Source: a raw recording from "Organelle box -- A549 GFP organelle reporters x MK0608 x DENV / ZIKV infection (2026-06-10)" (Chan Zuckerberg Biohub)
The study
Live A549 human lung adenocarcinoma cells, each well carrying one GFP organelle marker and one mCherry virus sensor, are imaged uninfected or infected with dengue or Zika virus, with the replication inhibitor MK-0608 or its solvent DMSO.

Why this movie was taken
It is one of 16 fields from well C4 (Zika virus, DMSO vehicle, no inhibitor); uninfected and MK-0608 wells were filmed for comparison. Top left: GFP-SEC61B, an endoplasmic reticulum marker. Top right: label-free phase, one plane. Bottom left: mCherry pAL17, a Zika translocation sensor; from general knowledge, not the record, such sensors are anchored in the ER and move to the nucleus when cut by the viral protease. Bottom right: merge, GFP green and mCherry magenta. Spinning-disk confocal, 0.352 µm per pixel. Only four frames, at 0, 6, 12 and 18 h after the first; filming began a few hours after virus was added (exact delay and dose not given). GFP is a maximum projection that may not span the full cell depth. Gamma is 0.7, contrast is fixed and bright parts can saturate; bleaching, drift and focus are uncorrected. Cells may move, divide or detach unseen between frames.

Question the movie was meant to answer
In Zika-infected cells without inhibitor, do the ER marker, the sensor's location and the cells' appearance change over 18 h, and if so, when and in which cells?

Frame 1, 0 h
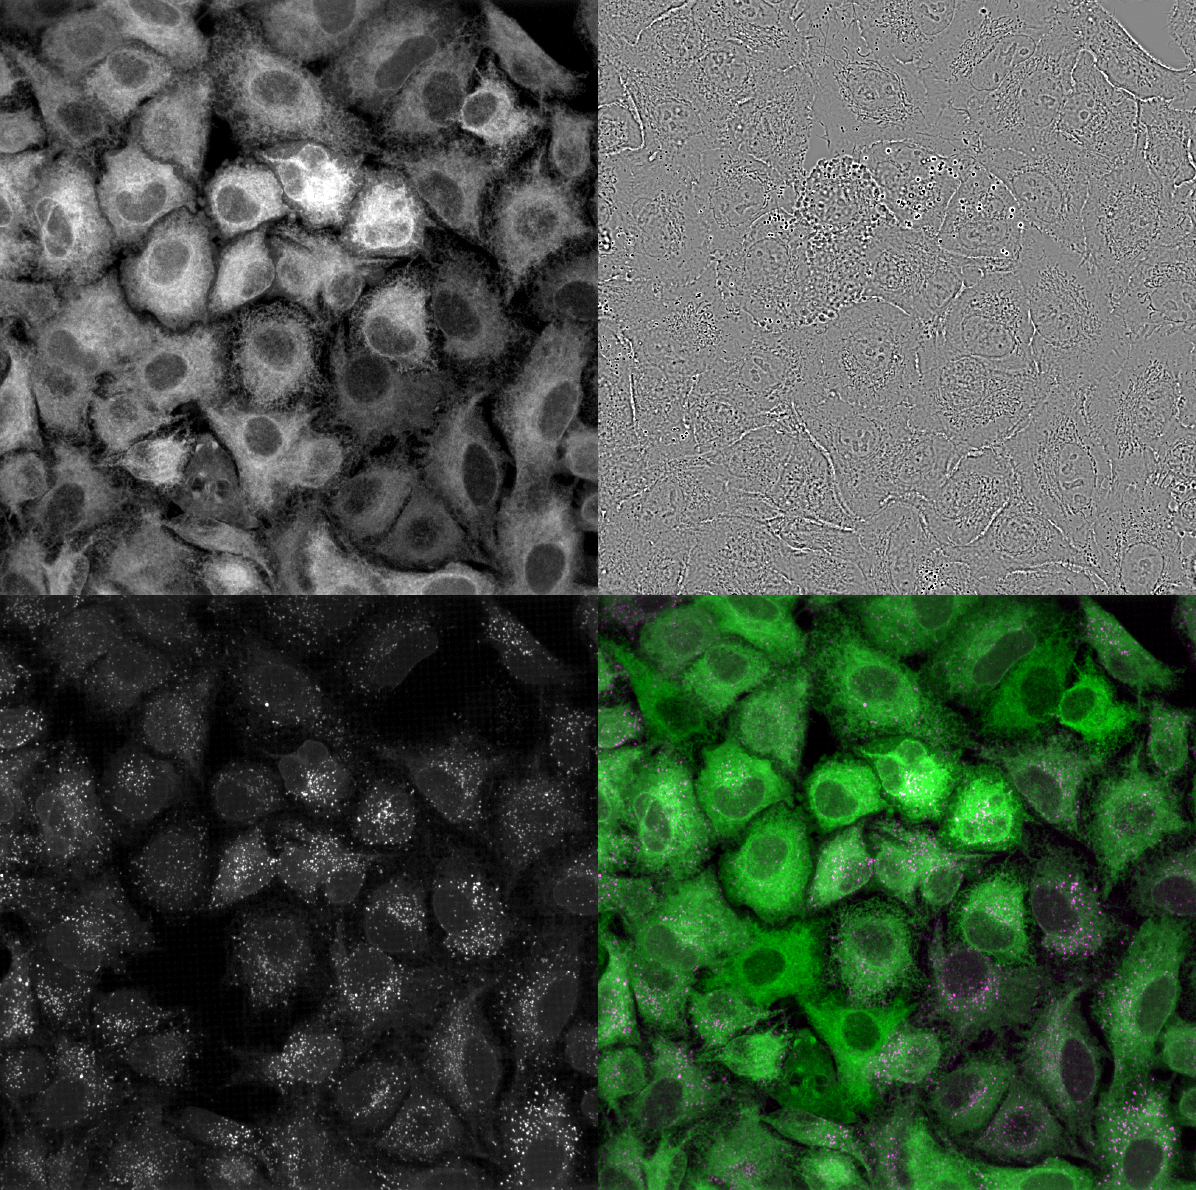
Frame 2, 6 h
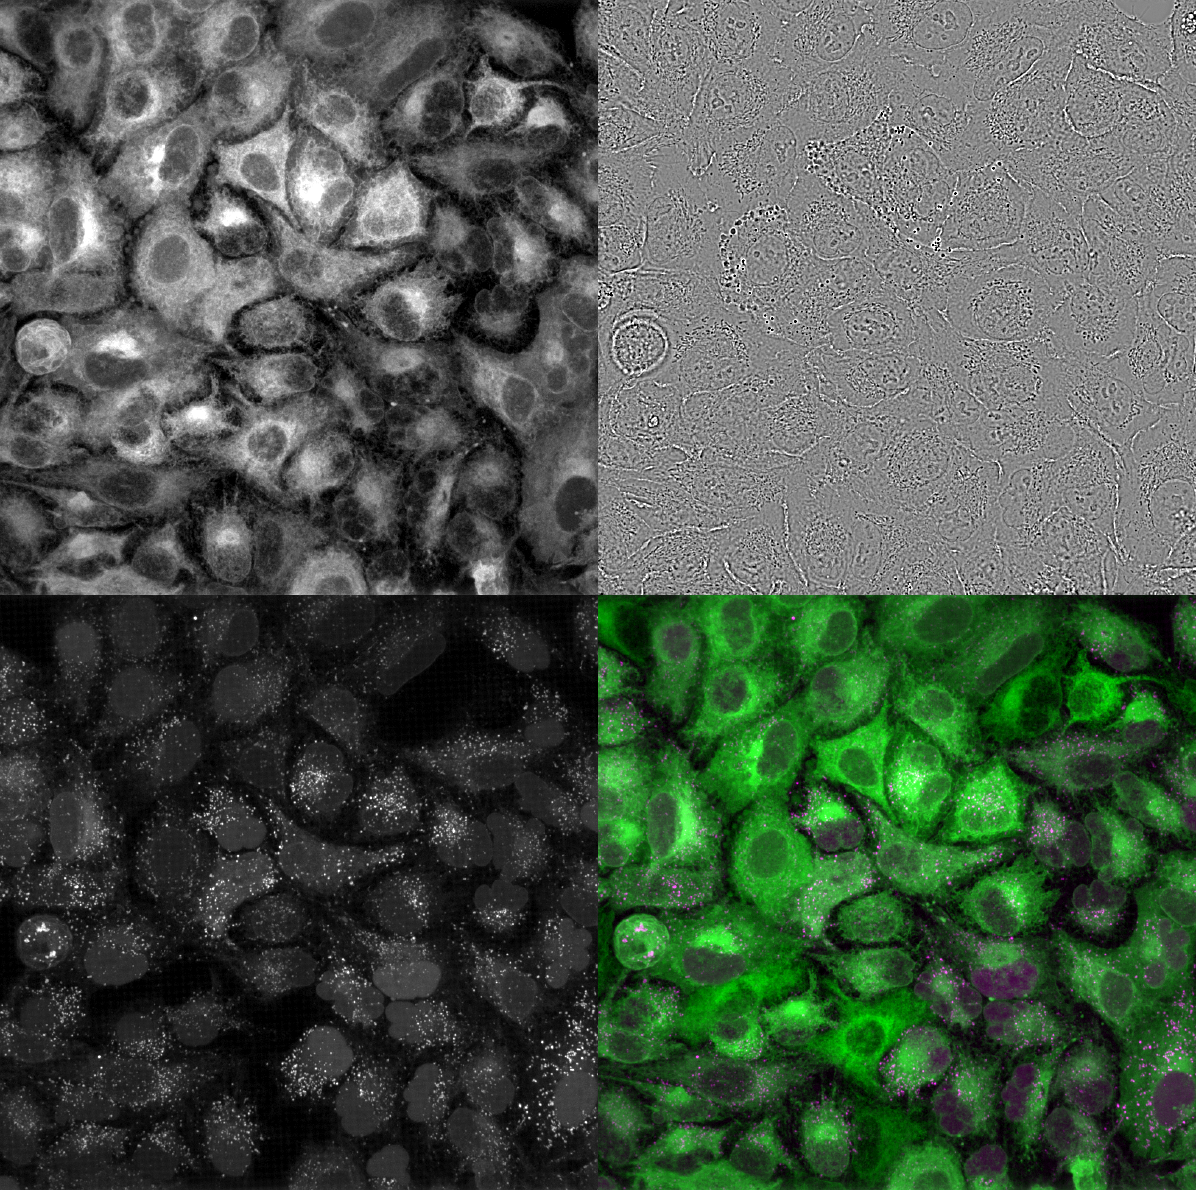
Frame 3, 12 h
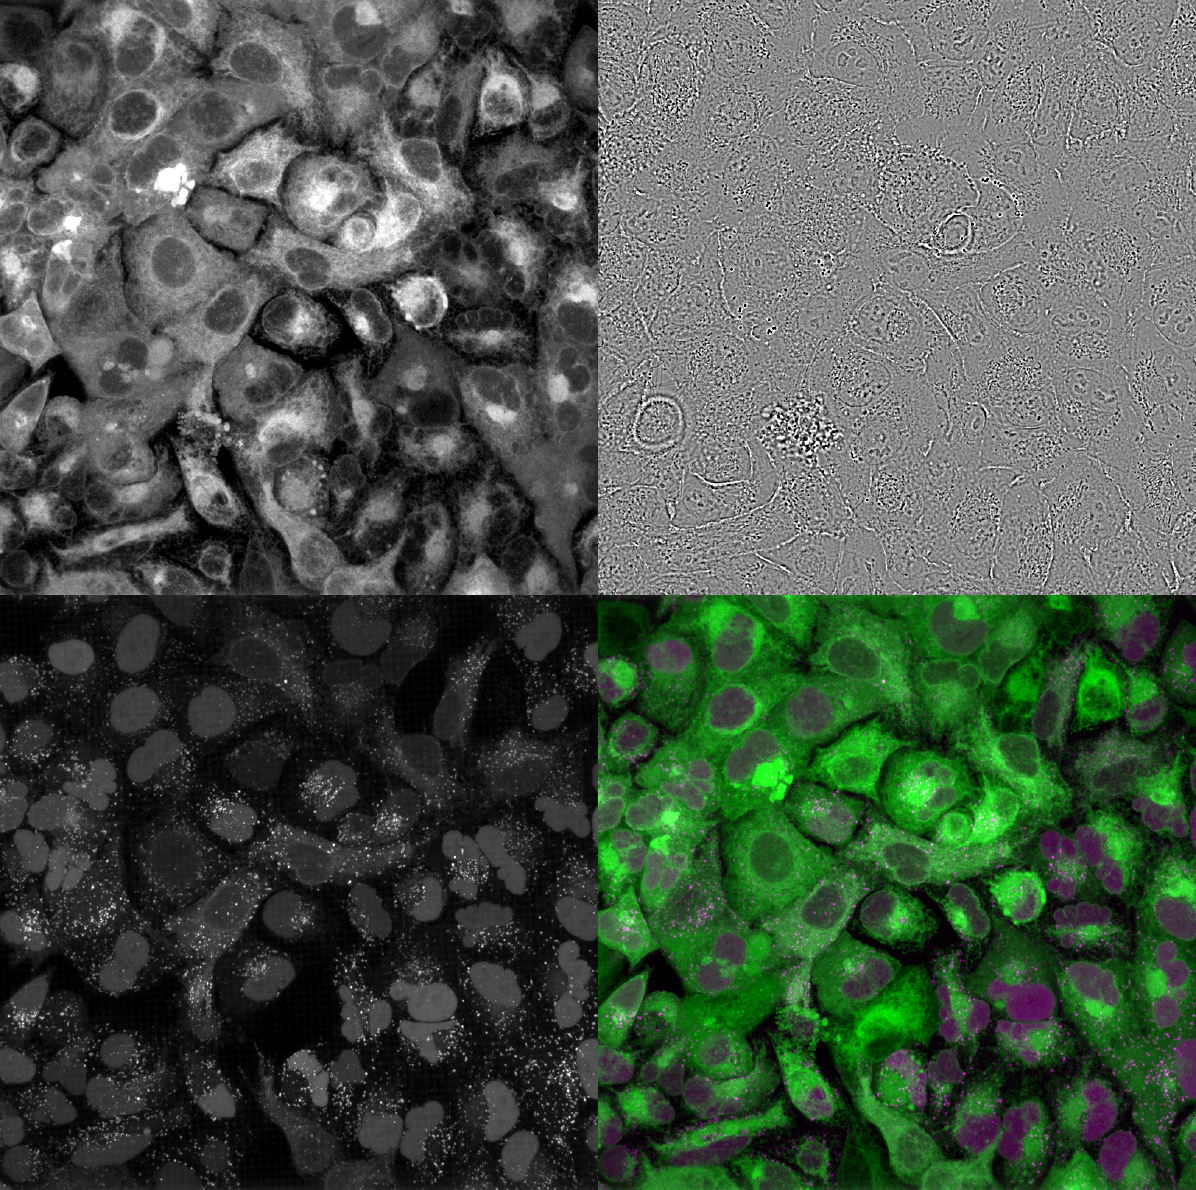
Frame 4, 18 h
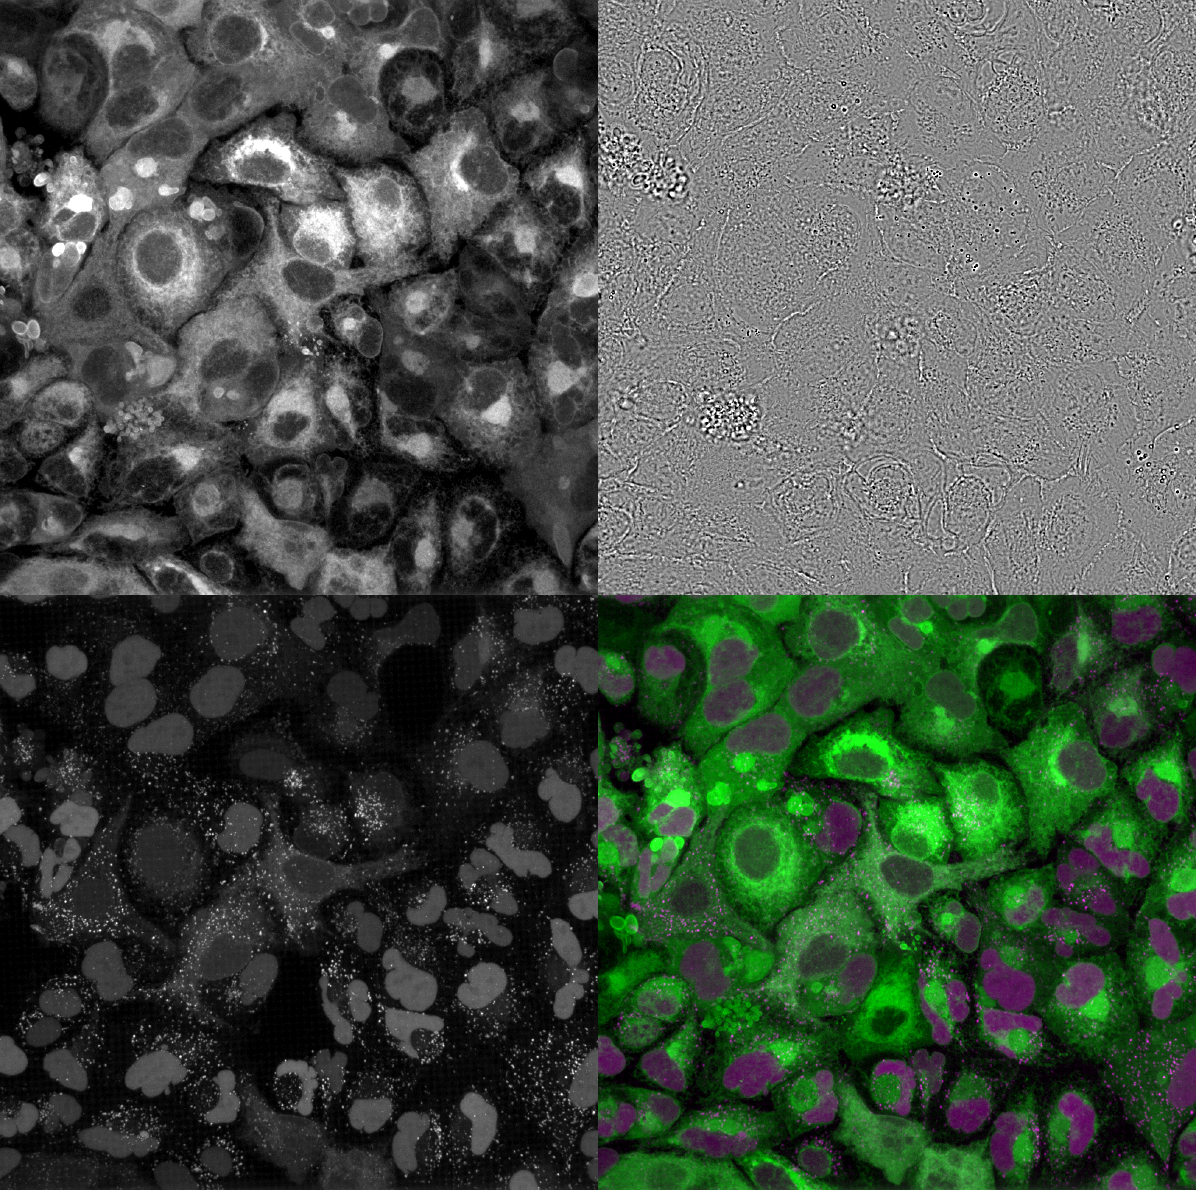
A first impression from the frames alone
Sensor-filled nuclei become lobed or C-shaped around compact ER masses. Seen: as SEC61B patches become denser and rounder, adjacent nuclei are indented, lobed or wrapped around them, and many contain clear sensor. Known from other work: flaviviruses gather ER and replication sites beside the nucleus, but the role of microtubules is disputed. Inference: the deformation may report force from a cytoskeletal cage or motor-driven gathering, or a softened lamina. The large central cell shows that ER can gather without this deformation. A few lobed nuclei also occur in uninfected A549 cells.

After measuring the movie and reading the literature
Folded nuclei face ER clumps in Zika infection
In 26 of 31 dented nuclei measured in Zika-infected lung cells, the hollow held more endoplasmic reticulum marker than nearby cytoplasm, but whether infection causes the denting, and how, is unproven.

The decisive comparisons are missing or negative, so they come first. Nuclear shape could not be measured the same way in uninfected cells, whose nuclei show only as dark holes in GFP; methods using those holes lost or rounded lobed nuclei. With the sensor, infected and MK-0608 nuclei do not differ: solidity below 0.90 in 22 of 74 against 5 of 27 (p=0.32). Within infected fields, shape tracks neither sensor nor ER compactness. Infection as the cause of lobing is therefore untested, and the proposed mechanism more so.

What is seen is clear. Many sensor-filled nuclei are lobed, dumbbell-shaped or bent into a C around bright SEC61B in the main field and two other fields of the same well. Where such a nucleus is concave, the hollow holds more SEC61B than nearby perinuclear cytoplasm in 26 of 31 nuclei (median ln ratio 0.60); another segmentation agrees, 20 of 24. The same holds in 6 of 7 drug-treated nuclei. Only 4 uninfected pockets were measurable, 1 positive. No rotation null was run, and pockets lie close to the nucleus. Projection leaves contact in depth unknown, and lobes at another height could be missed.

Uninfected counts are lower, 4 of 44, but by the weaker outline method; by that method 3 of 19 main-field nuclei were already below 0.90 at 0 h. Scalloped nuclei occur without virus.

The first reader placed lobing alongside ER densification in frames 3-4. By eye, in the lower right of one field, nuclei are mostly oval at 0 h and many are multi-lobed at 6 h, when ER is still loose; dense masses follow. This was not counted or tracked by lineage. Loose ER gathering and division may fall in the same unseen interval.

The best explanation is an inference from print. In A549 cells Zika and West Nile viruses gather replication membranes and ER at the microtubule-organising centre in a vimentin cage; in West Nile-infected A549 microtubules condense around cluster and nucleus, and nocodazole prevents clustering (PMC13288479). Such tightening could fold the nucleus. Another live study found ER cluster movement independent of microtubules (PMC10754076). This movie has no tubulin, vimentin or lamin marker and cannot choose between cage, soft lamina, division and ordinary A549 lobing.

The record says nothing of nuclear shape. Papers were read by keyword without figures, and one likely paper could not be opened. What remains as new is modest: ER-filled nuclear hollows recorded live. A DNA label in every well, with tubulin and 10-minute frames, would settle cause and order.

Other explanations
1. Ordinary A549 lobing made visible by a sensor that fills the nucleus, with ER simply occupying any hollow. For: no infected/MK difference, 3/19 at 0 h, scalloped uninfected nuclei, no per-cell correlations. Against: <0.85 in 11/74 versus 0/44 uninfected, weakened by different outlining; uninfected pockets 1/4 positive, too few. About 20%.
2. Abnormal or ordinary division between 0 and 6 h leaving lobed or multi-part nuclei. For: lobes appear within one unseen interval and cells look smaller and more numerous by eye; Zika disturbs mitosis in neural progenitors (PMC5180086, abstract only). Against: hollows mostly face ER. Not excluded; about 20%.
3. The ER mass itself dents the nucleus. For: ER sits in hollows. Against: no correlation with compactness; by eye lobes precede density; the large central ER-rich cell stays round. About 10%.
4. Softened lamina or dying-cell collapse. Some cells die by 18 h; not testable. About 5%.

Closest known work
Nearest, opened by keyword passages: PMC13288479. Same: A549 cells, ZIKV and WNV, juxtanuclear clusters of replication vesicles with ER at the MTOC, vimentin cage, microtubules condensed around cluster and nucleus. Differs: fixed cells; keyword searches (indent, kidney, concave, distort, nuclear shape) returned no passage on nuclear lobing. Figures with Hoechst nuclei were not seen and may show it. Left as new: at most, lobed nuclei with ER-filled hollows recorded live with a sensor.

PMC10754076 (opened by passages): live ZIKV ER clusters converge at the nucleus, independent of microtubules and actin. Returned passages do not measure nuclear shape; the drug result conflicts with PMC13288479.

PMC9640912 (opened by passages): cleavable nuclear sensor plus ER marker for dengue; no nuclear-shape passage returned.

PMC10766649 (opened by passages): SUN2 links nucleus and cytoskeleton in flavivirus replication; no nuclear-shape result returned.

PMC8435300, PMC7708840, PMC12968617, PMC5180086: not opened, search openings only.

PMC5340982 (recalled from memory as a ZIKV factory and cage paper): could not be opened, so an earlier report there is unchecked.

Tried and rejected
Automatic GFP segmentation (outlines intercellular seams). Polar tracing (scores visibly lobed uninfected nuclei 0.93-0.94, failing its positive control). Seeded flood fill (most seeds fail). Unselected contours in either channel (merges, puncta and gaps; raw fractions not used, and they would put uninfected fields as lobed as infected ones). Shuffled GFP-only tiles: infected tiles were recognisable, so not a blind score. The first red segmentation dropped merged nuclei; a check re-curated them by hand, excluding puncta, cell-shaped signals and touching nuclei but keeping a few ambiguous multi-part ones. Curation was not blind.

